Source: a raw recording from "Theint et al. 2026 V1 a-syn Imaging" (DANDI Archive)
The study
The authors inject primary visual cortex (V1) of Thy1-jRGECO1a mice with alpha-synuclein pre-formed fibrils, which seed aggregates, or a control solution, and image the awake mice through a cranial window over the following months, as a model of early Lewy body dementia.

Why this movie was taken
It is one of many recordings, made to compare spontaneous and visually evoked activity between groups and over time. Here the mouse is head-fixed before a black screen, with no visual stimulus, 4 months after injection; the file does not say which injection it got. Two-photon imaging of upper layers of V1; the red indicator jRGECO1a brightens in neurons and their processes when they fire and does not report aggregates. Left: fluorescence. Right: rise above each pixel's 30th percentile in this clip (0 to +87%), same field; faint flickering grain is photon noise. Pixels 1.1 µm, each panel about 410 µm wide. 150 frames, 0.4 s apart (each averages four raw 10 Hz frames), a 1 min excerpt of a 5 min recording. Frames were rigidly aligned and smoothed; motion in depth remains, bleaching is uncorrected, and brief events are blurred.

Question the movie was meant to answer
Which neurons and processes are spontaneously active without visual stimulation, how often, and how strongly?

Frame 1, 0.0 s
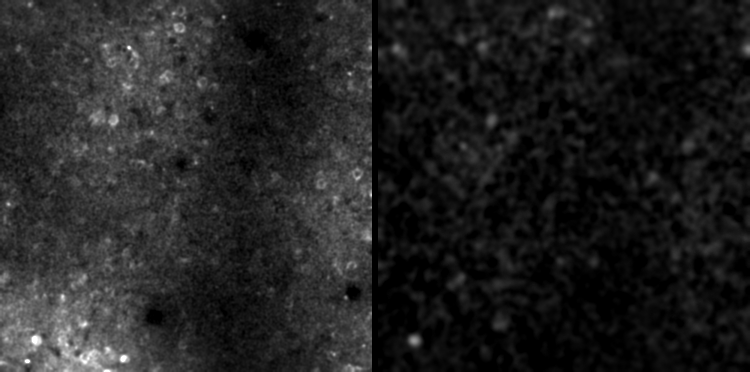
This is upper-layer V1 in an awake mouse, where Thy1-driven jRGECO1a labels mainly excitatory pyramidal neurons. When a neuron spikes, voltage-gated channels admit calcium, which brightens the indicator within a fraction of a second. In V1 of this mouse type the signal then halves in about 0.11-0.18 s [PMC6181368], so a short burst can come and go within one or two 0.4 s frames. Many somata appear as rings because the indicator carries a nuclear export signal. The hazy glow between them is neuropil, the tangle of dendrites and axons. Blood carries no indicator, so the round dark holes are probably vessels cut across, and the broad dim band probably lies under a surface vessel. A few somata at the lower left are filled and bright, perhaps from heavy expression or because the plane misses the nucleus, and the smallest bright specks may be indicator held in lysosomes; brightness alone does not mean firing.

With a black screen, activity must come from recurrent cortical, thalamic and arousal-related input. The experiment asks how often and how strongly cells fire, since synuclein aggregates might alter excitability.

The network is now mostly quiet. One filled soma at the lower left stands modestly above its baseline, and a ringed soma in the upper left more weakly. A faint oblique streak near that cell could be a dendrite, but it barely exceeds noise.

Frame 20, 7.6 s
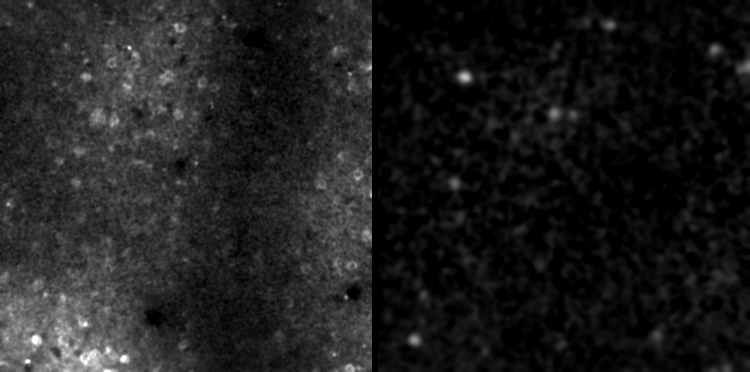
Spontaneous firing here is sparse, passing between small, changing sets of neurons. By 0.8 s the filled lower-left soma seen at the start and a cell at the left border above its patch brighten strongly. A few somata above that patch and one at the right edge join at 1.2 s; most have faded by 2.0 s, but the right-edge cell climbs past the +87% scale before dropping by 2.4 s. A lower-left pair follows at 3.2 s and a top ringed soma at 3.6 s. After a quieter stretch, a soma in the upper-left half brightens strongly at 6.0 s. That soma is now dark, while another above it stands out, with a dimmer neighbouring pair and scattered weaker cells. Such brief, local rises fit short spike bursts, probably driven by shared recurrent or arousal-related input.

A second filled soma, at the lower margin of the patch, behaves differently: it stays raised from about 2.0 to 6.4 s, dipping near 3.6 s as neuropil signal rises. Neighbouring rings, specks and vessel shadows keep their form, so a shift of the imaged plane is unlikely to explain it. The cell may fire steadily while the network is quiet, though slow calcium handling in an unusual cell is also possible.

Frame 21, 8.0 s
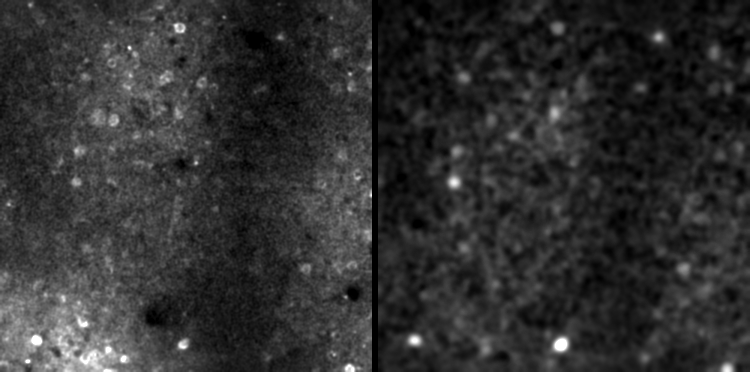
The network shifts from isolated firing to a broader, loosely synchronous event within one 0.4 s step. A soma at the bottom, beside the round vessel shadow, goes from barely visible to beyond the +87% scale, fitting a burst of spikes. A cell left of centre, weakly raised at 7.6 s, climbs further, and others join near the top of the dim band, at the lower right and at the bottom right edge. One filled lower-left soma rises to nearly +80% with them. Meanwhile the upper-left soma that led the previous frame decays, so the active set keeps turning over.

Diffuse neuropil signal also rises across the whole field, by about 15-18% in the lower two thirds but only about 8% near the top. This probably reflects calcium entering many dendrites and axons at once during a shared input, perhaps an arousal fluctuation or a recurrent burst. The resting pattern of rings and vessel shadows is otherwise unchanged, so the cells and processes probably brightened in place. Faint streaks in the neuropil may be dendrites, though they barely exceed noise.

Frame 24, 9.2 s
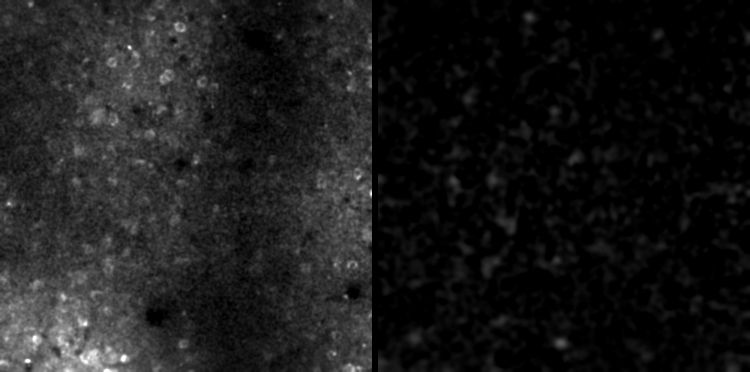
The shared event ends within about a second, after its active set turns over once more. The bottom soma stays near its peak at 8.4 s, drops clearly at 8.8 s and is only faintly raised now, as expected when spiking stops and pumps and exchangers clear calcium. The left-of-centre cell declines sooner. Meanwhile, a pair of somata left of the dim band's upper part strengthens at 8.4 s and several other cells brighten by 8.8 s, led by one near the top, so firing is loosely staggered rather than locked together.

By 9.2 s nearly all somata and the neuropil have fallen to baseline, much of it in one 0.4 s step. The indicator's fast decay allows this: with a half-decay below 0.2 s [PMC6181368], cells that had only just risen can vanish within one frame once they stop spiking. A long, straight process, probably a dendrite, fades at the same time, while resting rings and vessel shadows stay put. The shared drive has therefore probably waned, although single spikes too weak to see could continue.

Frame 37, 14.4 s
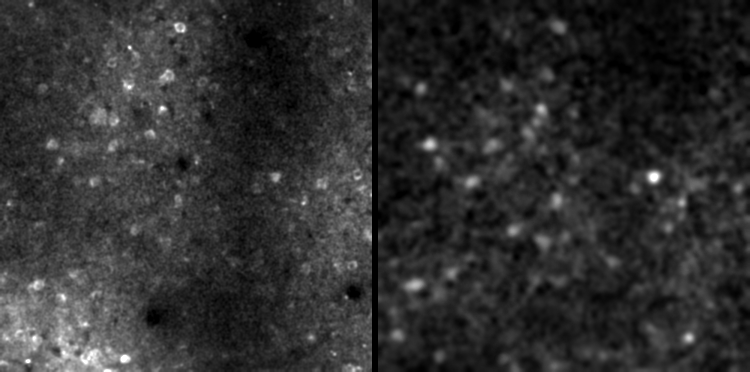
The network moves from isolated bursts to a second broad, loosely shared event. Firing is sparse until 12.0 s, with a lower-right soma at 10.4 s and a top ringed soma and a lower-left one active together at 10.8 s. At 12.8 s one upper-left neuron exceeds the +87% scale, and three short processes radiating from it also light up, matched in brightness only by a cell at the top border. This fits a strong spike burst that back-propagates and opens calcium channels in the proximal dendrites. Its processes are almost gone by 13.2 s, but its soma falls more slowly, from about +65% then to about +30% by 14.0 s, so a few more spikes probably follow the burst. Several other somata brighten with it, while most neuropil stays low.

By 14.4 s many modestly active somata span the field, led by a cell at the right margin of the dim band that was barely visible before. Neuropil rises by about 14-17% over most of the field and about half as much at the upper left. Shared recurrent or arousal-related input probably recruited them, because the somata and processes brighten together while the resting anatomy stays the same.

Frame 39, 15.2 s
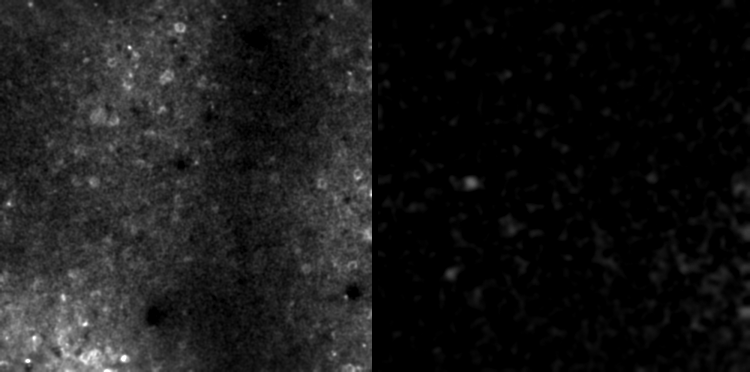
The second broad event collapses within 0.8 s, with cells dropping out one after another. By 14.8 s the cell at the dim band's right margin, which led the event, has fallen from about +83% to +29%, while a left-of-centre soma holds its level and several others decline more gradually. That spread fits staggered firing, with spikes ending at different times in different cells. By 15.2 s the left-of-centre soma is the clearest survivor, with a weaker one nearer the lower-left patch; probably these fired latest or longest.

Neuropil also drops to or slightly below its baseline almost everywhere, with faint patchy signal left toward the lower right. Calcium clearance can be this quick, since the indicator's signal halves in under 0.2 s [PMC6181368], so the abrupt fall of the leading cell is what a short burst should look like. Rings look fainter because the active cells and the glow around them have dimmed, while the underlying pattern of somata and vessels persists. The shared input has probably lapsed rather than the tissue having moved.

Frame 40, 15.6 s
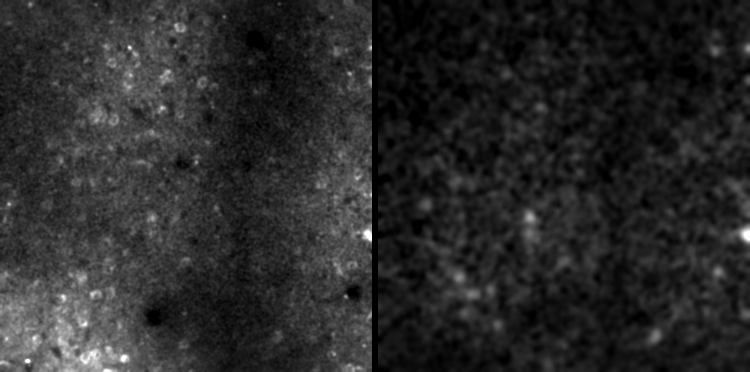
The network rebounds from its brief collapse, so the shared input probably comes in pulses less than a second apart. Neuropil recovers by about 10% across most of the field in one 0.4 s step, least at the upper left. Many dendrites and axons are probably taking up calcium again while only a few somata have yet fired. The vessel shadow at the top of the dim band looks darker against this brighter surround, and several lower-left cells show clearer rings as they brighten; the rest of the anatomy keeps its pattern.

Against that background, a neuron cut by the right edge surges past the +87% scale, with a short process leading from it, fitting a spike burst; it fired in the same place at 2.0 s. A small soma left of the dim band also brightens, with a dimmer patch just below it that could be its dendrite or a second cell. The left-of-centre soma that outlasted the last event has fallen close to baseline, so its firing has probably ended and its calcium has been cleared.

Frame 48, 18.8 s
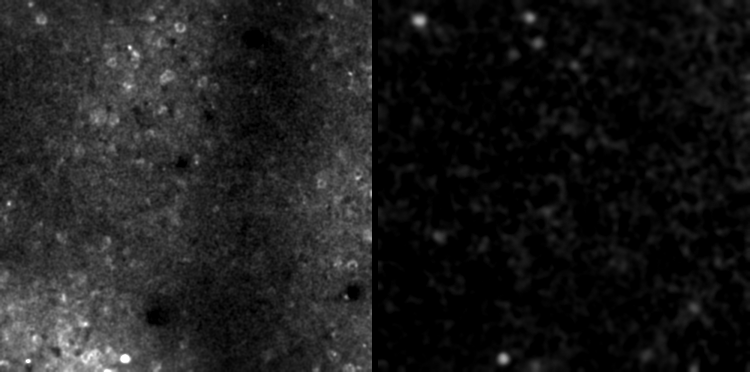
The network fires as a rapid succession of small groups, not one sustained event. At 16.0 s about ten scattered somata light up together on a broad neuropil rise, including a strong one near the lower-right vessel, while the right-edge cell declines. At 16.4 s a soma just above the lower-left patch climbs to about +85% to take the lead, and by 16.8 s most of this group are dim. At 17.2 s a mostly different set follows, led by a ringed neuron right of the dim band, with a short process below it that is probably a dendrite. Brief recurrent or arousal-related input probably recruits each group. The right-edge cell rises again at 17.2 s, fitting a second burst.

That ringed neuron halves by 17.6 s, lingers weakly and is near baseline by 18.8 s, so scattered spikes may follow its burst. A soma beside the small vessel left of the dim band stays partly raised from 16.0 to about 18.4 s, which calls for prolonged or repeated spiking because the indicator itself decays much faster.

Now neuropil is low, with a top-left ringed soma and others near the top newly raised, probably firing. The filled soma at the lower margin rises as the network quietens, as it did at 2.0-6.4 s.

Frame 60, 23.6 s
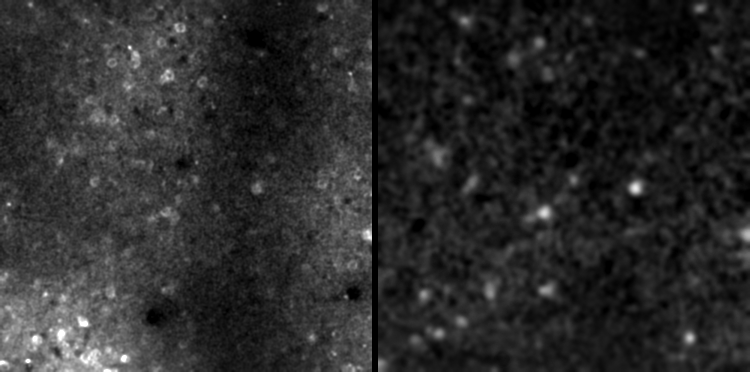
The network produces two shared events with different leading cells, separated by a lull that a few cells break. Two upper-left somata lead the first: one is already near +84% at 19.2 s, while its neighbour peaks at 20.0 s. By 19.6 s several other cells have joined, and neuropil is up by about 17% at the upper left but only about 5% at the lower right. This regional bias fits a local recurrent or arousal-related input. The earlier cell is dim by 20.4 s, while its neighbour stays bright until its steep fall by 20.8 s. Their spiking therefore probably ended at different times and calcium was then cleared.

At 22.4 s two cells that had joined the first event, one left of the leading pair and one near the top of the dim band, fire together again above +70% with little change in the neuropil. By 22.8 s nearly all signal is at or below baseline. Then, by 23.6 s, a soma inside the dim band and another to its left lead a new set, probably bursting, as neuropil recovers by 6-13%. The right-edge cell and several lower-left somata rise with them, a second pulse of shared input with mostly new members.

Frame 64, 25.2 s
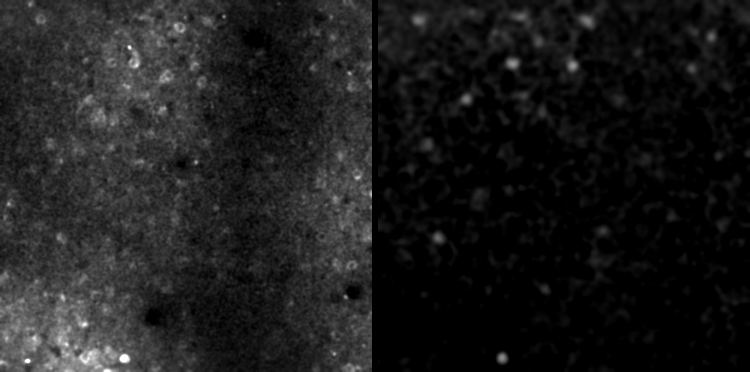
The second shared event ends within about 0.8 s, and one neuron then fires almost alone. The dim-band soma and the one to its left fade through 24.0 s, while a cell beside the latter briefly brightens, so spiking is still staggered. By 24.4 s nearly all of that set, including the right-edge cell, has returned to baseline. Each falls by about a third to a half per 0.4 s step, slower than the indicator's own decay, so a few late spikes probably trail each burst.

A soma above the lower-left patch, dark at 24.0 s, surges at 24.4 s, peaks near +76% at 24.8 s and is much dimmer by 25.2 s. A short spike burst probably explains this, since the cells around it barely change.

Now several somata near the top are modestly raised, while neuropil is slightly above baseline at the upper left and slightly below it at the lower left. Local firing probably contributes to this faint gradient, as at 19.6 s, but it is too small to say more. The filled soma at the lower margin is weakly raised again in this quiet stretch.

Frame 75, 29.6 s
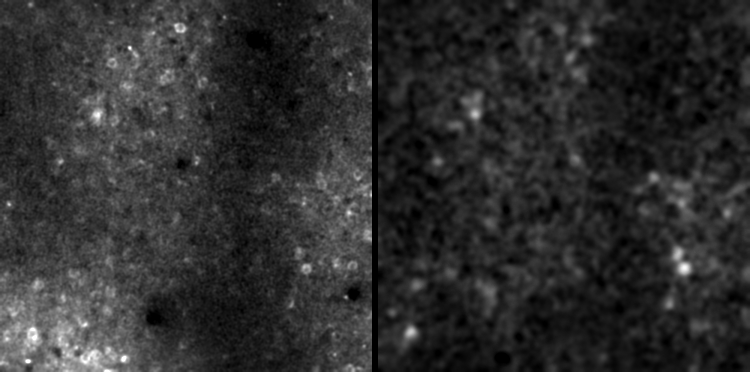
The network produces another run of small, successive firing groups after a lull. Between 26.8 and 27.2 s several upper-left somata brighten in one 0.4 s step, the leader reaching about +77% at 27.6 s, and shared recurrent or arousal-related input probably made these cells burst. The filled soma at the lower margin stays raised through the start of this run and then fades by 28.4 s. By 28.0 s most of the first group has faded, and a different set leads, including an upper-left soma, a top one and one at the right, some of which were already rising at 27.6 s, so the active set turns over again.

At 28.8 s neuropil is below baseline near the top but raised by up to about 11% below, while a lower-right and a lower-left soma fire. The shared input therefore seems to reach different parts of the field at different times.

Now neuropil is raised by about 11-17% everywhere and a lower-right pair leads. One of the pair was already up at 28.8 s and climbs again; its neighbour joins only now. The upper-left soma that was active at 28.0 s returns after falling to baseline, fitting a second burst.

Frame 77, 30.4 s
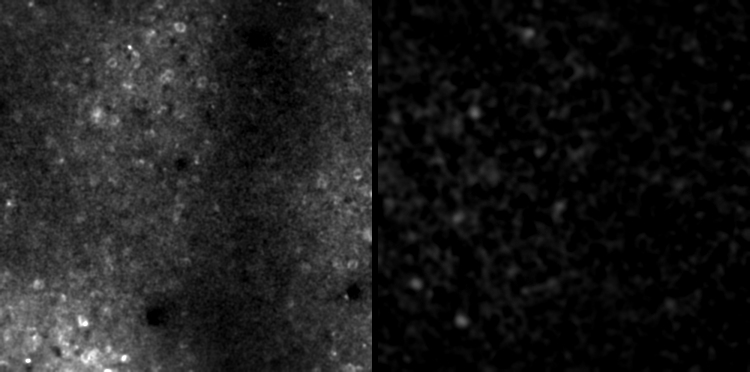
The shared event ends within 0.8 s, but one neuron bucks the trend. An upper-left soma, already raised at 29.6 s, brightens to about +70% to lead the field at 30.0 s while neuropil around it falls, so it probably kept spiking as the shared input waned. It is much dimmer by 30.4 s, as expected for calcium clearance once its spikes stop.

The lower-right pair declines in sequence: the upper cell is nearly gone by 30.0 s while the lower one persists, weaker, and is at baseline by 30.4 s. Their spiking probably ended about half a second apart, although they sit side by side and rose in the same event.

By 30.4 s neuropil is at or below baseline nearly everywhere. The pattern of rings, specks and vessel shadows is the same as during the event and only its brightness has fallen, so this is probably a real pause in shared activity. It can still hide sparse single spikes, which this indicator and averaging could miss.

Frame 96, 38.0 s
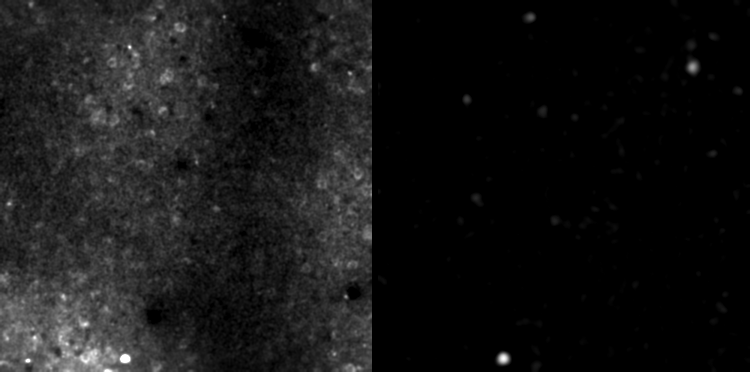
The network moves from small, changing firing groups into its deepest lull so far, during which a few neurons still stand out. A soma above the lower-left patch flares at 31.2 s; one on the left rises at 31.6 s and peaks with a top ringed soma at 32.0 s. An upper-left soma brightens at 32.4 s, peaks near +84% at 33.2 s, is silent by 34.4 s and returns at 35.6-36.0 s, fitting separate bursts. At 33.2 s neuropil rises by up to 18% at the lower left and hardly at the upper left, another regional event. The right-edge cell exceeds the scale at 34.4 s and its short process lights with it, so spikes probably invade that dendrite. An elongated body above the round vessel shadow is raised at 35.6 s and gone by 36.8 s.

From 36.8 s until now nearly all signal is 5-8% below baseline across the whole field, while the anatomy stays the same, so shared input has probably dropped away. The filled soma at the lower margin, the one that stayed bright at 2.0-6.4 s, switches on at 37.2 s and holds above +60%. Its repeated rise in quiet periods suggests firing that runs opposite to the network. A cell right of the dim band is also probably firing.

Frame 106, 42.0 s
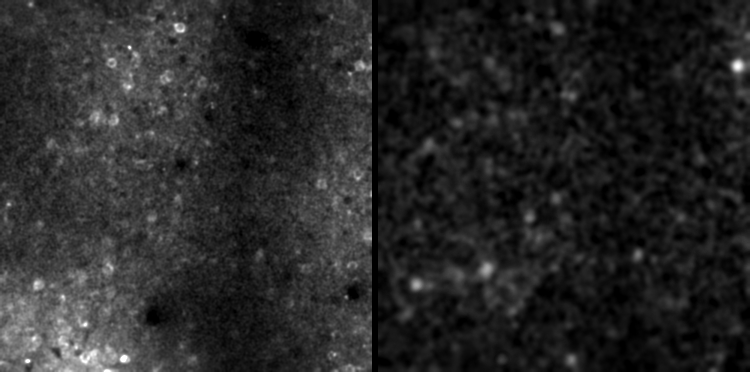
The network leaves its lull through a quick relay of firing groups. A cell right of the dim band reaches +79% at 38.4 s. By 38.8 s a soma at the top left corner, one near the left side and one above the lower-left patch stand far above baseline. An upper-left soma then surges to about +85% at 39.2 s as the left-side cell declines, and all of these upper-left and left cells are faint by 40.0 s. The staggered peaks fit bursts ending at different times, each followed by calcium clearance. A brief movement probably accompanies 38.8-40.0 s, when some rings at the top soften, but it is too slight to create surges this strong. An upper-left cell and the cell right of the dim band, now in a second burst, lead at 40.0 s. The left-side soma rises weakly again at 40.8 s before activity thins at 41.2 s.

Now neuropil is raised by about 6-11% almost everywhere, and a cell near the upper right border, already rising at 41.6 s, leads at about +76%. Two lower-left somata are probably firing as well. The filled lower-margin soma fades by 40.0 s, partly recovers while the network is quiet from 40.8 to 41.6 s, and drops again as neuropil rises.

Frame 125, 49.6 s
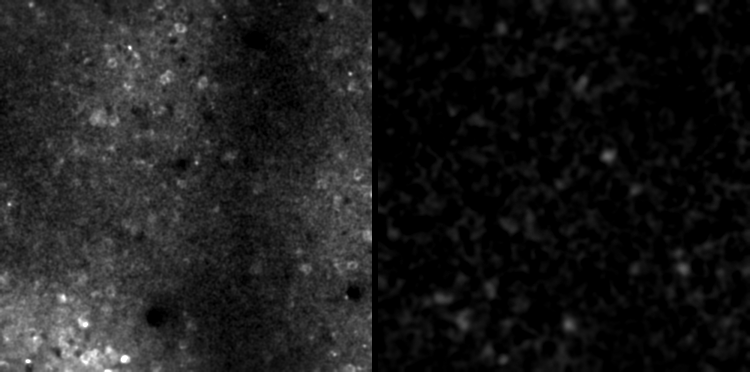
The network produces the broadest shared event so far, strongest on the left, then a run of smaller groups. Neuropil climbs from 42.4 s to about 15-19% above baseline on the left and 11-12% elsewhere at 42.8 s, when a top ringed soma, an upper-left neuron and several cells below it flash together. That upper-left neuron saturates the scale, then peaks again at 44.4 and 45.2 s, so it fires repeated bursts as neuropil comes and goes. Two neighbours to its lower left join it, one at 42.8 and again at 44.4 s, the other at 44.4 s. This recurring company suggests shared input or local recurrent coupling, but does not show that the cells excite each other. By 45.6 s all three are down and another soma just below is bright.

Firing then passes elsewhere. At 45.2 s a lower-left soma and one beside the small vessel flare as neuropil rises toward the lower right. At 47.6 s a cell above the round vessel shadow and one at the top border exceed +80% on another broad neuropil rise of 6-14%. At 48.8 s two cells at the top border fire in a lull, when the filled lower-margin soma also brightens. Now only a few modest signals remain and neuropil is back at baseline.

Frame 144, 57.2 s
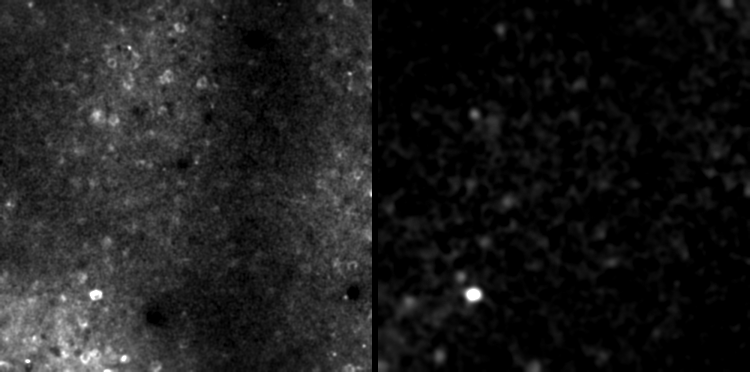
The network passes from a brief shared rise through a deep lull into new firing, and one neuron keeps returning before its strongest burst. At 50.0 s an upper-left soma and several others flash while neuropil rises by 6-11%. By 50.8 s almost all neuropil is below baseline, with the anatomy unchanged, so shared input has probably lapsed. The filled lower-margin soma rises weakly, reaching about +50% at 51.2 s, as in earlier quiet spells; a cell near the upper right border also fires at 51.2 s.

By 52.0 s neuropil has recovered, and it peaks at 52.8 s. A soma just above the lower-left patch, up since 51.6 s, leads at about +79%, with a close pair left of the dim band that is gone by 53.6 s. The leading soma stays moderately raised, exceeds the scale at 54.0 s and remains partly raised through 54.8 s, when a cell to its left outshines it. Both are dark by 56.0 s, after a cell at the bottom border stays bright from 54.8 to 55.6 s.

The first soma climbs again at 56.8 s and now saturates while neuropil stays low and its neighbours change little. This is probably intense spiking, with calcium filling the cell body.

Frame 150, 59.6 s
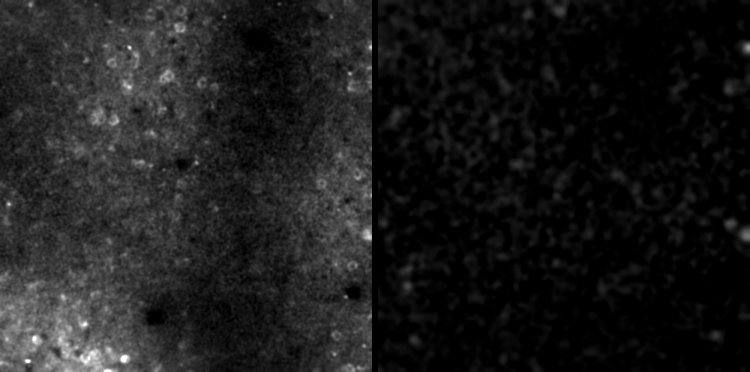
The neuron that burst at 57.2 s keeps firing for more than a second while other cells fire briefly in succession. Its soma stays at or above about +73% through 58.0 s, then falls to about +33% in one 0.4 s step and to a faint trace by 58.8 s. Because the indicator's signal halves in under 0.2 s [PMC6181368], the plateau probably means continued spiking, and only the final step shows calcium clearance. Its ring remains in view and neuropil changes little.

The soma at the bottom border that was bright at 54.8-55.6 s flares again at 57.6 s and is down by 58.0 s, fitting a short burst. One above the small vessel left of the dim band then stays bright through 58.4 s, joined by a ringed cell beyond the band's right margin that fades at 58.8 s. Both probably fired.

The right-edge cell surges to over +80% at 59.2 s without a large neuropil rise and lights its short process again, so this is probably another of its bursts. It is now weaker, and few cells stand out. The minute thus shows sparse, rotating firing, punctuated by shared rises. With the injection unknown, none of it can be attributed to synuclein.

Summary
Pyramidal neurons in V1 admit calcium when they spike, and jRGECO1a reports it as a brief flash that fades as calcium is cleared. Its signal halves in about 0.11-0.18 s in such mice [PMC6181368], so signals that last a second or more probably mean continued spiking. Without a visual stimulus, firing was sparse, and small, changing groups took turns. Broader, loosely shared rises came near 8.0, 14.4, 16.0, 19.6, 23.6, 29.6, 42.8, 47.6 and 52.8 s, the largest at 42.8 s (neuropil up 11-19%), with deep lulls near 4.0-5.2, 22.8, 36.8-38.0 and 50.8 s. Some rises were regional, such as the upper-left one at 19.6 s. Recurrent or arousal-related input probably recruited these groups, but neither was measured.

The strongest bursts stood out from their surroundings: an upper-left neuron at 12.8 s, another at 42.8-45.2 s in repeated peaks, and one above the lower-left patch that stayed bright from 56.8 to 58.0 s.

The resting pattern of somata and vessels stayed the same through rises and lulls, so most changes are probably neural rather than focus. A slight movement near 38.8-40.0 s is the exception, and very small depth shifts cannot be excluded.

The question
The movie answers much of this for its one minute. About 100 sites, mostly somata, rose above roughly +50% at least once, and about half did so in two or more separate episodes. The right-edge cell did so about seven times, including 2.0, 15.6, 23.6, 34.4 and 59.2 s. Processes were seen less often: short ones lit up around the 12.8 s neuron and beside the right-edge cell, and a long one showed faintly at 8.0-8.4 and 31.6 s.

Strength is only relative: the best bursts exceeded +87%, where the scale saturates, while 0.4 s averaging blunts brief events and silent cells were not counted. One minute, with unknown injection, gives no reliable rates or group comparison.

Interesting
1. Neighbouring upper-left neurons kept recurring company: one peaked at 42.8, 44.4 and 45.2 s, with one neighbour at 42.8 and 44.4 s and another at 44.4 s. Two other cells fired together at 19.6 and again at 22.4 s. This could reflect local ensembles or shared input. I am fairly sure of the timing, but not of any connection. Faster multi-plane imaging with pupil and running records could test for repeating groups; targeted optogenetic stimulation could test coupling.

2. The 12.8 s burst lit short processes around its soma, while the 57.2 s burst showed no clear processes. Back-propagating spikes may engage proximal dendrites more in some bursts, but the second cell's dendrites may simply lie outside the plane. Confidence is low to moderate. Volumetric imaging of sparsely labelled cells with simultaneous electrical recording would test it.

3. A filled soma at the lower margin of the lower-left patch brightened mainly in lulls, by up to about 75%, and stayed up for two seconds or more (4.0-6.4, 37.2-39.2 s), while its neighbours kept their appearance. It may be a neuron whose firing runs opposite to the network, or an unusual cell with slow calcium handling; nuclear filling was not seen in the original Thy1-jRGECO1a lines [PMC6181368]. I am fairly sure of the timing, unsure of the cause. Z-stacks, a nuclear label, electrical recording and later staining for phosphorylated synuclein could distinguish these.

